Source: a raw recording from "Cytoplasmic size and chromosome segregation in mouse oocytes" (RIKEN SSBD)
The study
The authors halve or double the cytoplasm of mouse oocytes, film them alongside controls, and ask whether cytoplasmic size affects the spindle, which forms without centrosomes, and the chromosomes in meiosis I.

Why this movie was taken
It belongs to the set of live recordings used to compare oocytes of different sizes. Whether this oocyte is halved, doubled or a control was not recorded, nor was the stage at the first frame. Left panel: confocal fluorescence, a maximum projection of 11 planes 4 µm apart, so depth is lost. Green (EGFP) is probably spindle microtubules and magenta (mCherry) probably chromosomes; both are inferred, as the archive names no markers. Right panel: transmitted light, middle plane only. The field is 53 µm (0.119 µm per pixel) and may not contain the whole cell. 200 frames, about 5.03 min apart, 0 to 1000 min; 14 are missing and black. Jumps of the whole field are probably the microscope re-centring. Images are smoothed, with gamma 0.8 and fixed contrast per channel; bleaching is uncorrected.

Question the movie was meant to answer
How do the spindle and chromosomes behave over time in this oocyte, for comparison with oocytes of other cytoplasmic sizes?

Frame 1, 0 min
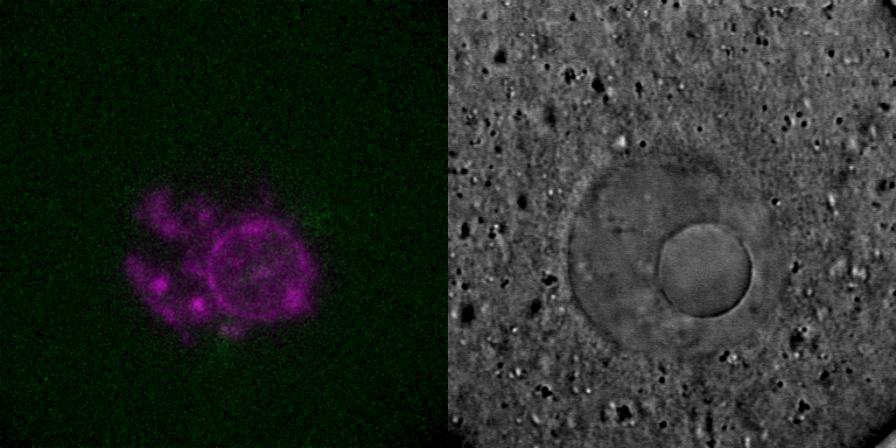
This is a mouse oocyte still in prophase I, with its nucleus, the germinal vesicle, intact. In transmitted light the nucleus is a smooth sphere about 25 µm wide, free of the granules and vesicles that crowd the cytoplasm, and it holds one large nucleolus of about 11 µm. Chromatin, the probable mCherry label, forms a rim around that nucleolus, with further strands and bright clumps, probably chromocentres, elsewhere in the nucleus. This resembles the "surrounded nucleolus" arrangement, which in other work marks fully grown oocytes that are transcriptionally quiet and competent to mature.

Such oocytes are normally held in arrest by high cAMP. When it falls, CDK1 activates, the nuclear envelope breaks down and chromosomes condense into bivalents. Lacking centrosomes, the oocyte builds its spindle from many microtubule-organising centres and chromosome-driven nucleation, then moves it to the cortex to divide unequally.

No spindle exists yet: the probable microtubule signal is near background, with only faint patches beside the nucleus that could be organising centres. The experiment asks whether cytoplasmic volume, which supplies spindle components and dilutes nuclear contents after breakdown, alters spindle assembly and chromosome alignment. The cell extends beyond the field, so its size class cannot be judged here.

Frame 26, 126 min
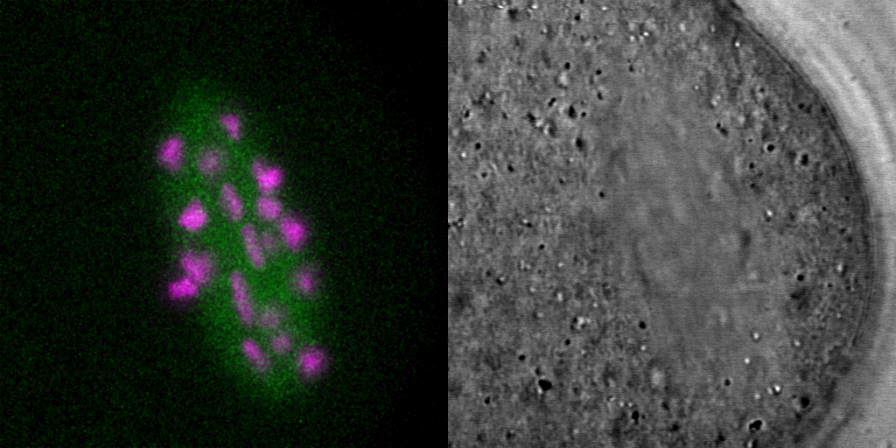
The oocyte has resumed meiosis and built an elongated, apparently bipolar spindle without centrosomes. By 20 min its chromatin was condensing into threads and its nucleolus had shrunk from about 11 to 8 µm. By 25 min the nuclear outline was gone, leaving a pale area with a small nucleolar remnant, and by 35 to 40 min condensed chromosomes formed a compact cluster. This order fits CDK1 activation, which in other work halts nucleolar activity and dissolves the envelope.

Probable microtubules were clear among the chromosomes by 45 min. The spindle lengthened from about 26 µm at 60 min to 38 µm at 85 min, then held near 40 µm; outward sliding by motors such as kinesin-5 probably drives this. It excludes granules from its region.

The chromosomes are in prometaphase: they remain scattered along most of the spindle, many along its margins, with no plate. Some appear stretched parallel to its axis, perhaps under opposing pulls, though attachments cannot be seen. An elongated shape about an hour after envelope breakdown seems early, since stable bipolarity took 3.4 ± 1.3 h in other mouse oocytes (PMC7253481), but a projection cannot test its three-dimensional stability. The chromosomes stay roughly 23 to 28 µm from the visible cortex, so no clear migration shows in this plane, though movement in depth would be missed. The cortical arc fits a circle about 66 to 69 µm wide, a minimum if the plane misses the equator, so the size class stays open.

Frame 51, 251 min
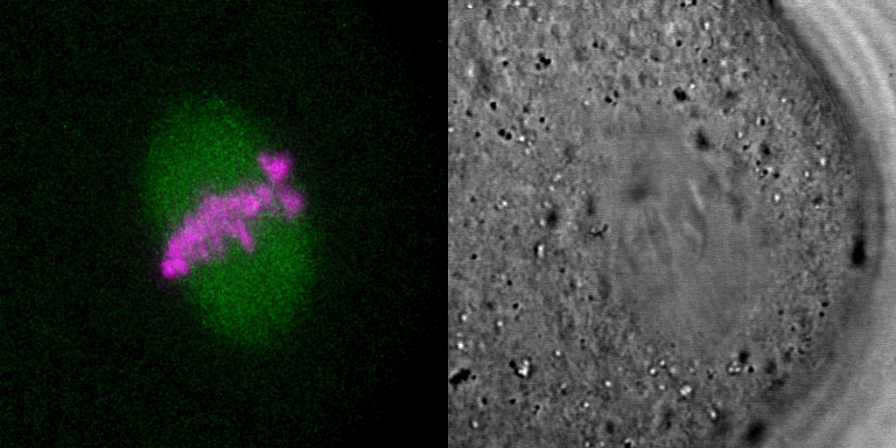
The oocyte is gathering its bivalents at the spindle equator, moving from prometaphase toward metaphase I. Chromosomes spread over about 30 µm of the spindle at 126 min, and still scattered at 146 min, now form an uneven plate roughly 6 to 7 µm thick. They cleared one half of the spindle by 166 min; stragglers in the other half joined by about 191 min, and the band then tightened more slowly. Alignment is incomplete: a small group sits off one edge of the plate and one chromosome projects toward a pole.

Chromokinesins and CENP-E probably push or carry bivalents inward, while kinetochores gradually gain balanced attachments to both poles; neither is visible here.

The spindle shortened from about 40 to 31 µm, mostly between 146 and 191 min as chromosomes congressed, and became a broader barrel. Kinetochore tension or pole focusing could explain this, although tilt would also shorten the projection. No homologues have separated.

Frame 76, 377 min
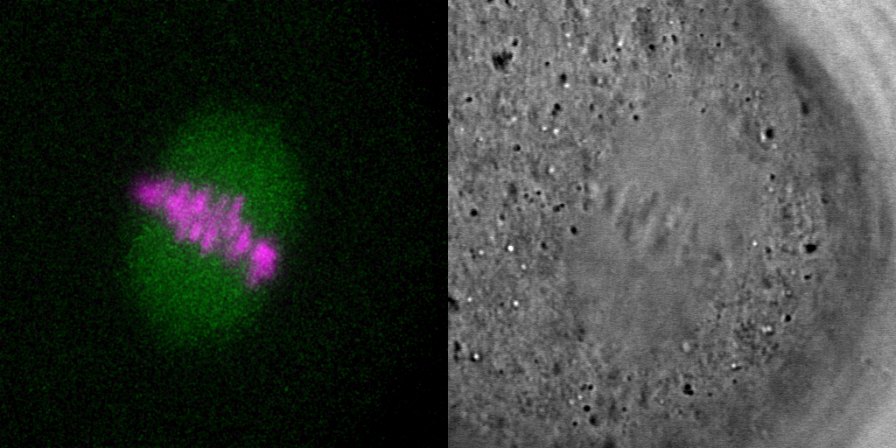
The oocyte has reached metaphase I and is holding there: its bivalents lie across the spindle equator as a band of parallel rods about 6 to 8 µm long, with no homologues separated. The apparent scatter at 271 and 291 min, when chromosomes spread into an oval, is best explained by the spindle tipping in depth. Its projected length dipped to about 27 µm, and both it and a narrow plate returned by 312 min, although brief misalignment cannot be excluded. By 337 min the stragglers seen at 251 min had joined the plate.

Rods aligned with the spindle axis suggest bivalents stretched between opposing poles while cohesin holds them together. APC/C probably remains too inactive to trigger cleavage, through the checkpoint or slow activation.

The spindle, otherwise steady near 30 µm, swung by roughly 60° overall. Actin-driven forces could turn it, as could rotation of the whole oocyte. It still lies side-on to the visible cortex, without clear approach.

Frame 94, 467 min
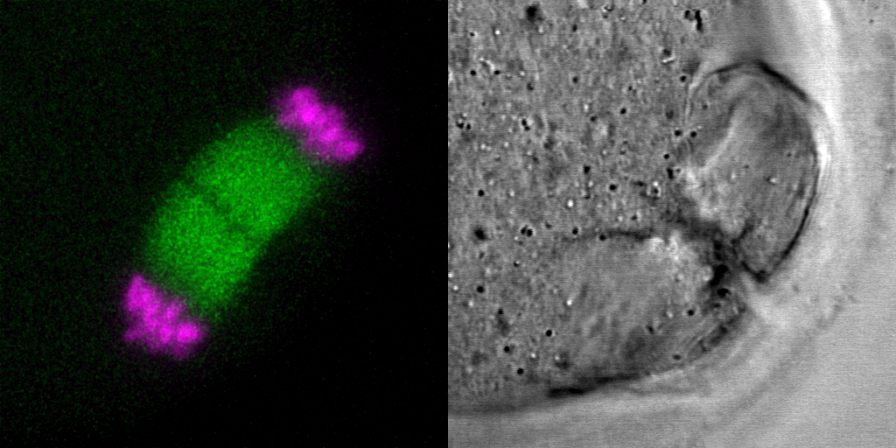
The oocyte has gone through anaphase I and begun cytokinesis. After a stable plate through 447 min, the bivalents formed a loose, wider band at 452 min, either early separation or the spindle tilting again. By 457 min two sets lay about 20 µm apart, and by 467 min they were compact and about 30 µm apart at opposite spindle ends. One faint piece trailed its set by about 3 µm at 457 min but no laggard is visible now. APC/C has probably triggered securin destruction, letting separase cleave cohesin along chromosome arms and free the homologues.

Between the sets, the microtubule array narrowed from about 17 to 13 µm and brightened, consistent with bundling into a central spindle. The thin dark line across its middle, already faint at 457 min, probably marks tightly packed antiparallel overlaps that exclude the marker.

A furrow had cut in from the nearby cortex to the midzone by 457 min, probably where centralspindlin and RhoA recruit actomyosin. Cortex bulges on either side, one lobe around each set. Early, one-sided furrowing of this kind has been described for spindles lying non-perpendicular to a nearby cortex (PMC6168559). Its speed suggests that the spindle was already near the surface, perhaps above or below the imaged plane. The spindle divides nearly parallel to the surface rather than pole-first, so the eventual polar body size remains uncertain.

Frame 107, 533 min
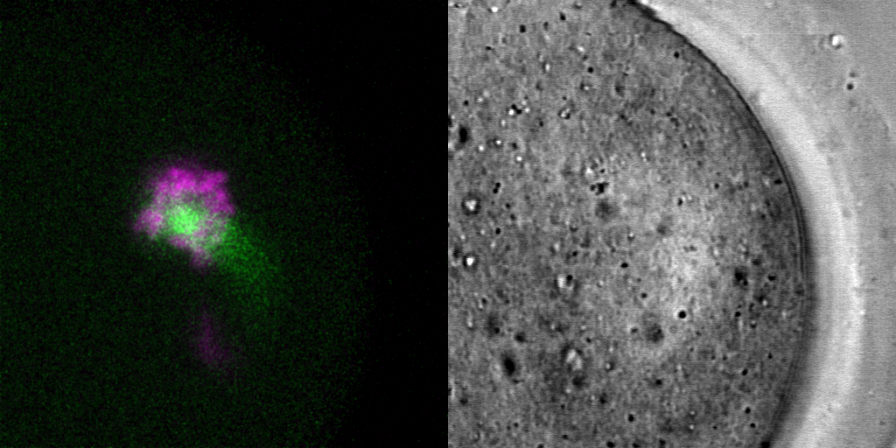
The oocyte has broken the symmetry of its division: of the two lobes that flanked the furrow, only one became a distinct, polar body-like protrusion, while granular cytoplasm refilled the other by 477 min and its chromosome set ended up on the oocyte side. Unequal cortical contraction probably pushed one pole out and let the other swing inward, correcting the parallel division.

From 487 to 513 min the microtubule array pinched and bent into an hourglass with a bright waist, consistent with the furrow compressing the central spindle toward a midbody.

The sets' projected separation fell from about 30 to 12 µm, and by 523 min they overlapped. The division axis, or the whole oocyte, probably turned into depth, carrying the lobe out of the middle plane; regression of the lobe would also leave this smooth cortex, so abscission is unconfirmed.

At 533 min one set, still condensed, rings a microtubule focus, either an end-on midzone remnant or early second-spindle assembly. The faint patch nearby may be the other set, near the stack's edge.

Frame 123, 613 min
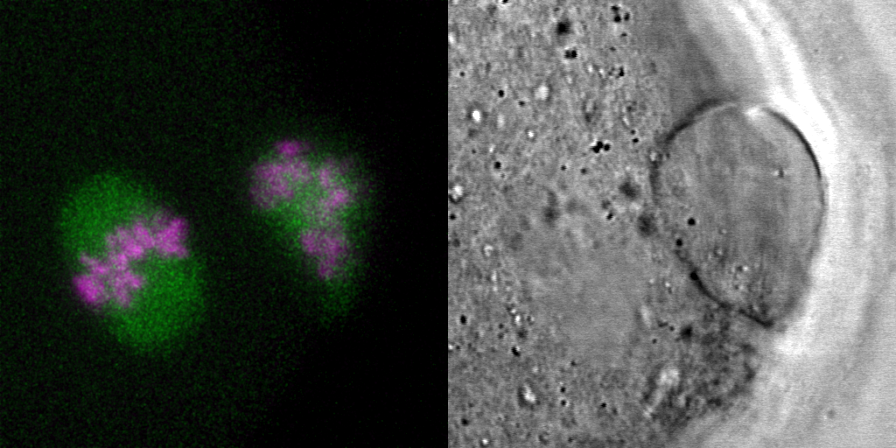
The oocyte has moved straight into meiosis II, rebuilding a bipolar spindle and aligning its chromosomes with no visible return to a nucleus. By 543 to 548 min the polar body was back in the middle plane with its own chromosome set, so its disappearance was rotation, not regression. A tapering microtubule bridge still joined the two arrays, thinned to a faint strand at 553 min and was no longer distinct after about 558 min, as expected for midbody disassembly, though membrane abscission cannot be resolved.

The oocyte's chromosomes lay scattered over an elongated microtubule mass about 25 µm long from 558 to 568 min, gathered across its middle by 578 min, sat on a shorter barrel by 588 min and tightened into a plate about 6 µm thick by 613 min. Other mouse oocytes also regain bipolarity far faster in meiosis II (PMC7253481). The new spindle is shorter than the first (about 23 versus 30 µm). Cyclin B resynthesis and Mos–MAPK signalling probably keep chromosomes condensed; Emi2 would then hold metaphase II, but arrest is not yet shown.

From 568 to 613 min the spindle and the polar body array turned the same way by roughly 80 to 95°, so much of this was probably rotation of the whole oocyte. The polar body, roughly 21 by 27 µm, also retains microtubules. Its chromosomes formed a compact bar by 568 to 578 min, mostly along the outer side of its array, then loosened into clumps without a clear plate.

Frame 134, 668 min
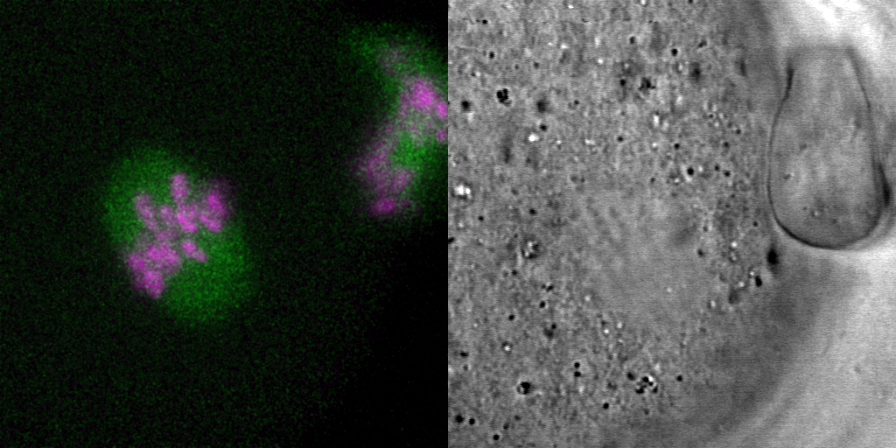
The oocyte is holding in meiosis II with a bipolar spindle. Sister chromatids have not separated into two sets, which is compatible with Emi2 restraining APC/C, though arrest is still unproven.

Its chromosomes have not kept a tight plate. They loosened into a wider band of distinct, short rods from 623 to 648 min, compacted at 658 min, then spread again. The spindle looked rounder at 623 min, about 21 µm long and 16 µm wide, so tilt explains part of this. At 668 min, however, it is back near 22 µm while the band is still loose, so some chromosomes may really be shifting about the equator as kinetochore attachments adjust.

The polar body's chromatin moved from about 22 to 30 µm away from the spindle, mostly by 643 min, and its profile narrowed to about 13 µm. Oocyte rotation or rolling of the polar body could produce both. A continuous outline now faces the oocyte, supporting separation, though a connection out of plane remains possible. Its chromosomes stay clumped, with microtubules forming a crescent beside them and no clear plate.

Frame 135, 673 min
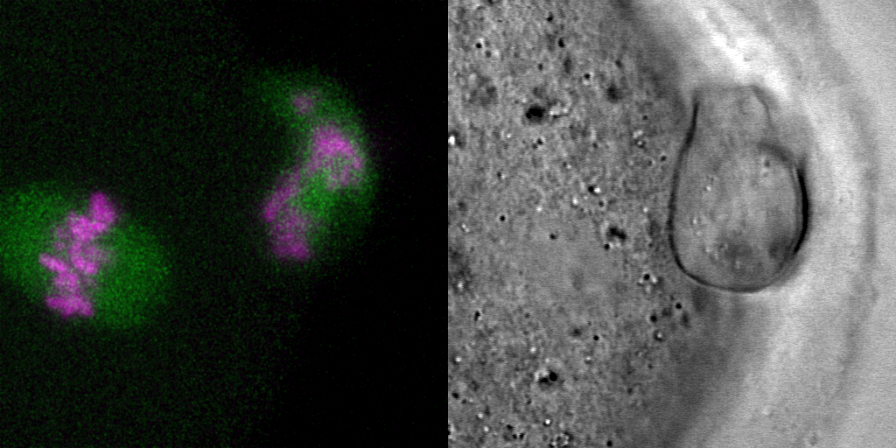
The oocyte remains in metaphase II, and its plate has tightened again, from the loose band at 668 min to one about 6 µm thick, with no sister chromatid separation visible. The spindle also turned by roughly 25° in projection in one interval, while its distance to the polar body chromatin stayed near 29 µm. Such a quick recovery alongside a change in spindle orientation favours tilt over lost alignment as the main cause of the earlier scatter, although chromosomes may also have re-centred. Whole-oocyte rotation or cortical actin forces could turn the spindle; its outer pole is cut off by the field, so its length cannot be compared.

The polar body changed more. Its smooth pear-shaped profile gained a notch on its outer side, with a curved boundary running inward from it, and its width rose from about 13 to 16 µm. Cortical contraction or folding probably causes this, but a turning, lobed cell or the start of a division could look similar. Its chromatin stays in irregular clumps, without a clear anaphase.

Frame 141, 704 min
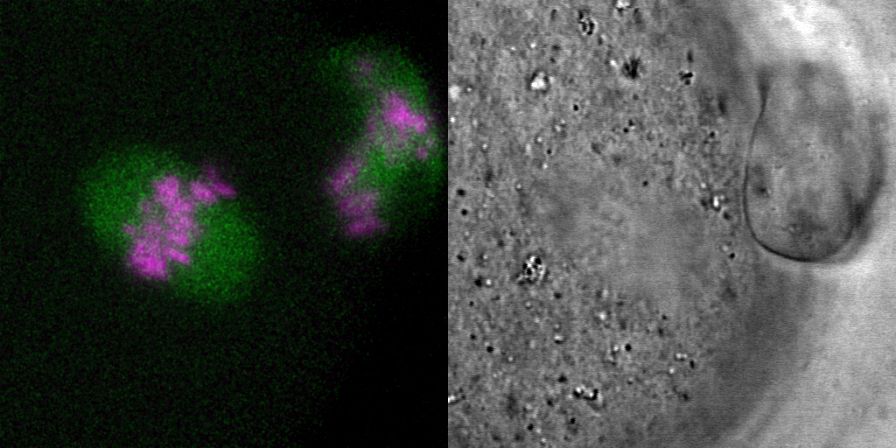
The oocyte is still in metaphase II, with sister chromatids unseparated about 115 min after its second spindle became barrel-shaped, which strengthens the case for arrest through Emi2. The whole spindle is visible again at about 23 µm, close to its earlier length. Its plate stayed compact through 683 min, opened at 693 min into a loop with a clear centre, and had closed by 704 min into an uneven band roughly 8 µm thick, with a small group projecting from one edge. A brief loop fits a plate seen obliquely as the spindle tips, because anaphase sets would not rejoin. Real adjustment at the margin remains possible.

The polar body's notch persisted to 683 min, softened by 693 min and is indistinct now, partly because focus shifted, while its chromatin clumps barely changed. Folding or cortical contractility therefore looks likelier than the start of division. Its chromatin now lies about 26 rather than 29 µm from the plate in projection, probably through small rotations of either cell.

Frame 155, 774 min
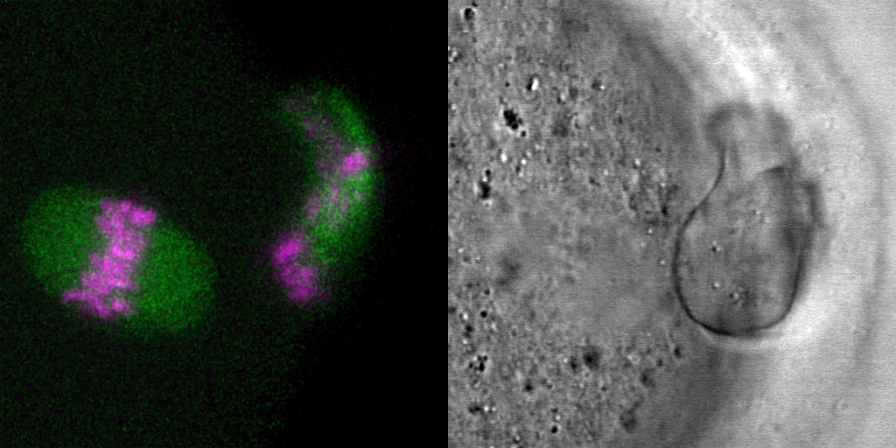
The oocyte continues to hold metaphase II, now about 185 min after its second spindle became barrel-shaped, with sister chromatids still unseparated, as expected if Emi2 restrains APC/C. Its spindle stays near 24 µm but rocks widely: the plate turned by about 20° up to 719 min, swung some 45° the other way by 744 min and settled about 15° from where it began. The uneven band became a straighter plate about 6 µm thick, with one short projection at its edge. It loosened briefly at 749 min, so tilt and small movements of individual chromosomes probably both contribute.

The polar body is constricting. A waist developed from 729 min and a curved boundary crossed it by 749 min, leaving a small lobe about 9 µm wide on a rounder body of about 15 µm. Because this has lasted, the earlier preference for folding over division is weakened. Cortical actomyosin could be driving division, fragmentation or a large bleb. Faint chromatin overlaps the small lobe, but most remains in the main body as an extended, clumpy crescent with microtubules alongside. No two clear sets appear, so orderly anaphase is unsupported.

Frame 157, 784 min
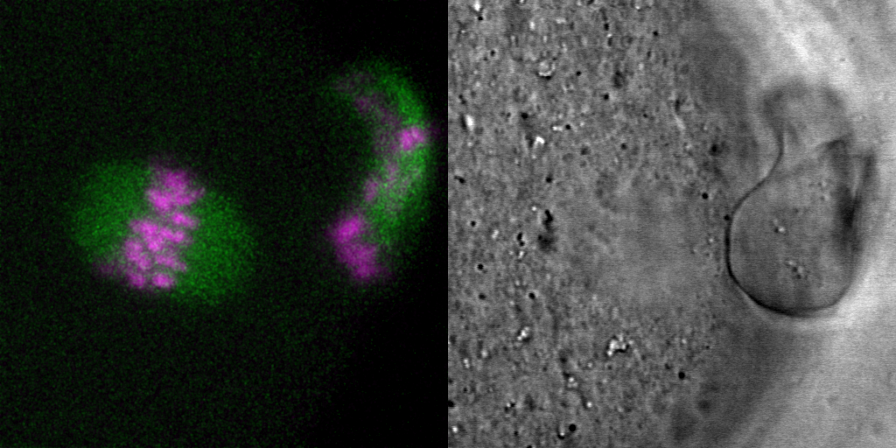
The oocyte is still holding metaphase II, with all its chromosomes in one equatorial band and no sister chromatid sets moving poleward. The band has opened slightly, from about 6 to 7 µm thick, so that separate short rods now show, several lying roughly along the spindle axis. That is the orientation expected of sister kinetochores pulled towards opposite poles, though the attachments cannot be seen. Because the bipolar spindle stays near 23 to 24 µm long, a small tilt or minor shuffling of chromosomes explains the looser band better than anaphase. The gap between the plate and the nearest polar body chromatin widened by only about 2 µm, within the range of earlier turning.

The polar body has neither pinched apart nor relaxed: its waist, curved boundary and small lobe persist, while its clumpy chromatin crescent and adjoining microtubules barely change. A stable constriction without sorting of chromatin into two sets suggests fragmentation or a large bleb rather than orderly division, but rapid cytokinesis is the only option these ten minutes weaken.

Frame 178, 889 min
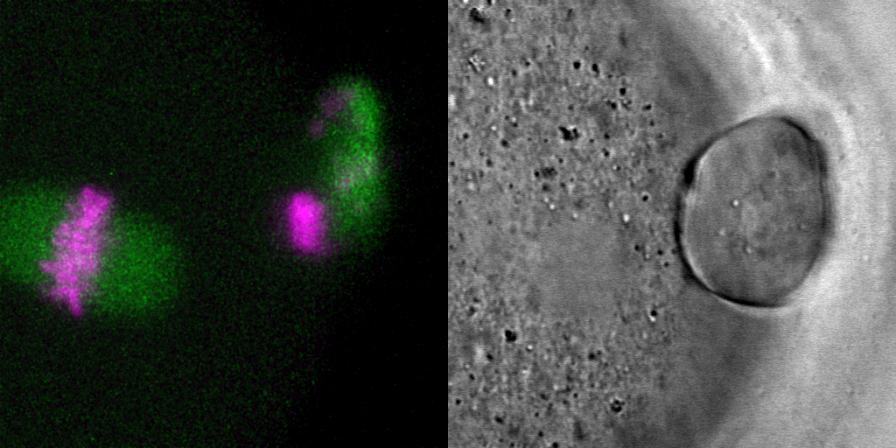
The oocyte is still holding metaphase II, about 300 min after its second spindle became barrel-shaped, which strengthens the case for arrest, probably maintained by Emi2 restraining APC/C. Its loose band tightened into a plate about 5 to 6 µm thick, with no sister chromatid sets moving apart. A short chromosome projection toward one pole at 874 min was gone by 889 min, consistent with attachment adjustment or tilt. The plate rocked by about 25° between 794 and 804 min and less afterwards, while the spindle stayed bipolar; one pole is now outside the field.

The polar body no longer shows its waist: the lobe grew blurred from about 799 min, and by 834 min the middle plane showed one smooth oval, now about 18 by 23 µm. Retraction of a bleb or regression of a furrow could do this. However, microtubules and some chromatin still project about 4 µm beyond the oval's far end, so the lobe has more likely moved out of plane. Completed division is not supported. Most visible chromatin has gathered into one compact clump inside the body, on the oocyte side of the microtubules, through compaction or overlap in projection, leaving fainter patches along the microtubule crescent.

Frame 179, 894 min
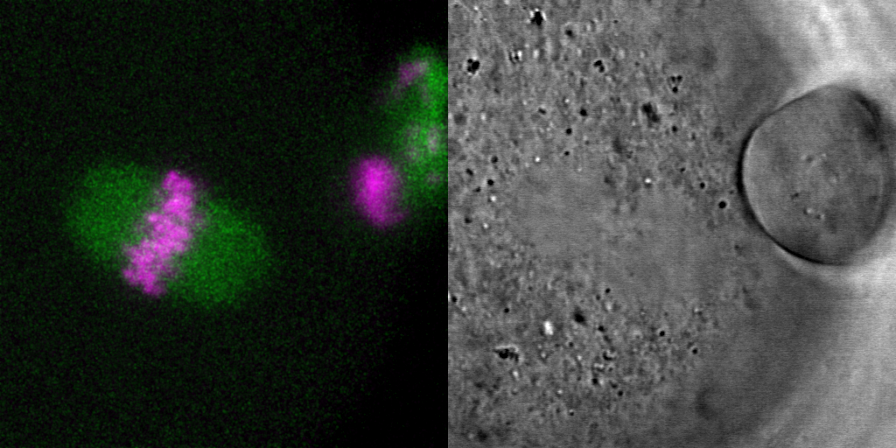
The oocyte is still holding metaphase II about 305 min after its second spindle became barrel-shaped. Its chromosomes remain in one equatorial band roughly 5 to 6 µm thick, with no sister chromatid sets moving poleward, as expected if Emi2 continues to restrain APC/C. With re-centring, both spindle poles are visible again. The spindle is about 25 µm long, close to its earlier 23 to 24 µm, so it has neither collapsed nor clearly elongated towards anaphase. Its broad halves exclude granules on both sides of the plate.

The plate turned by less than 10° and its edge is slightly more ragged, both within earlier fluctuations from tilt or small chromosome movements.

The polar body keeps a smooth, waistless profile, with one compact chromatin clump facing the oocyte and fainter patches along its microtubules. Its outer part is now cut off in fluorescence, so the fate of the former lobe remains unresolved.

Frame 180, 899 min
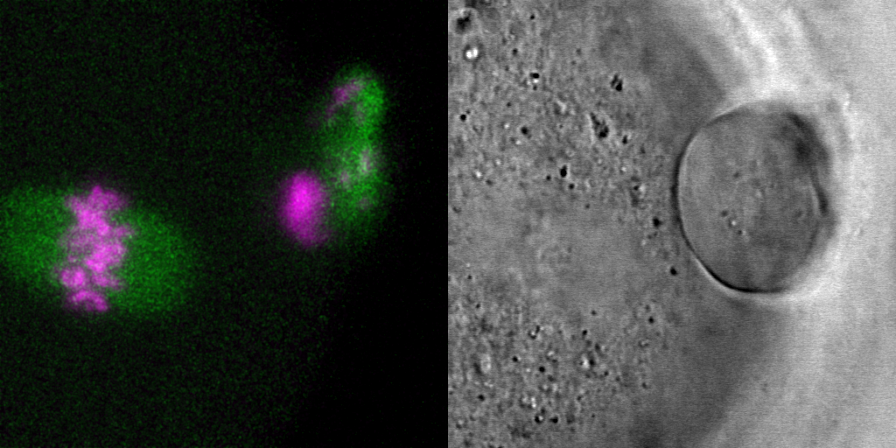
The oocyte is still holding metaphase II, about 310 min after its second spindle became barrel-shaped, but its plate has loosened from about 5–6 to 7 µm thick. Short rods and small loops of chromosomes now stand apart, yet they remain in one equatorial band between both spindle halves, without sister chromatid sets moving poleward. The plate also turned by about 10 to 15° in projection, so a small spindle tilt probably explains much of the opening, with minor shuffling of chromosomes still possible. The field cuts off one pole, so elongation cannot be tested.

The polar body's outer side is back in view, showing a dark fold and slight indentation. Its microtubules and faint chromatin still reach about 4 to 5 µm beyond the in-focus outline. This favours the earlier lobe persisting partly out of plane over its complete retraction, although a folded surface could look similar. The main chromatin clump stays compact, with no sign of anaphase.

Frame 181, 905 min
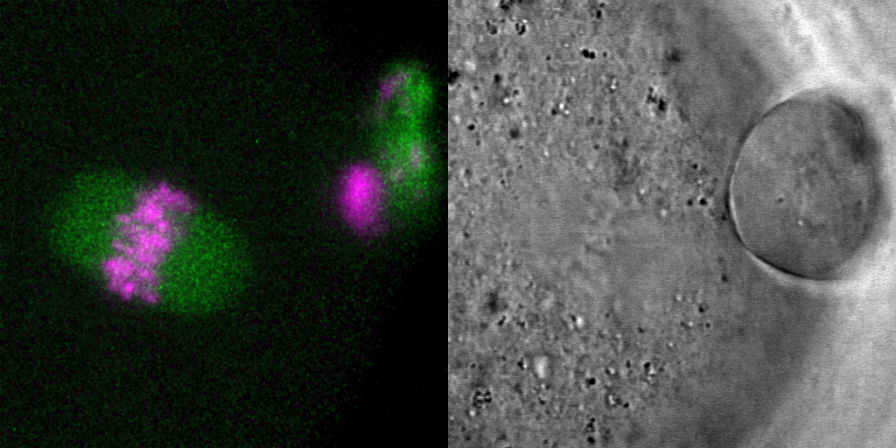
The oocyte is still holding metaphase II, about 315 min after its second spindle became barrel-shaped. With the whole spindle back in view, its length is about 25 µm, as at 894 min, so the looser plate at 899 min was not the start of anaphase elongation. The chromosomes have drawn into a slightly tighter, slanted band about 6 µm thick, with short rods projecting from its edges and no separated sister chromatid sets. The plate turned by roughly 15° with the spindle, while its distance from the polar body's main chromatin clump stayed near 25 to 26 µm. Spindle rocking, with some tilt, probably explains both changes.

The polar body's outer indentation has softened into a smoother outline with a diffuse dark patch. A focus shift or slight cortical relaxation could cause this. Its microtubules still reach about 3 to 4 µm past the in-focus outline, so an out-of-plane lobe remains possible, and its chromatin clump is unchanged.

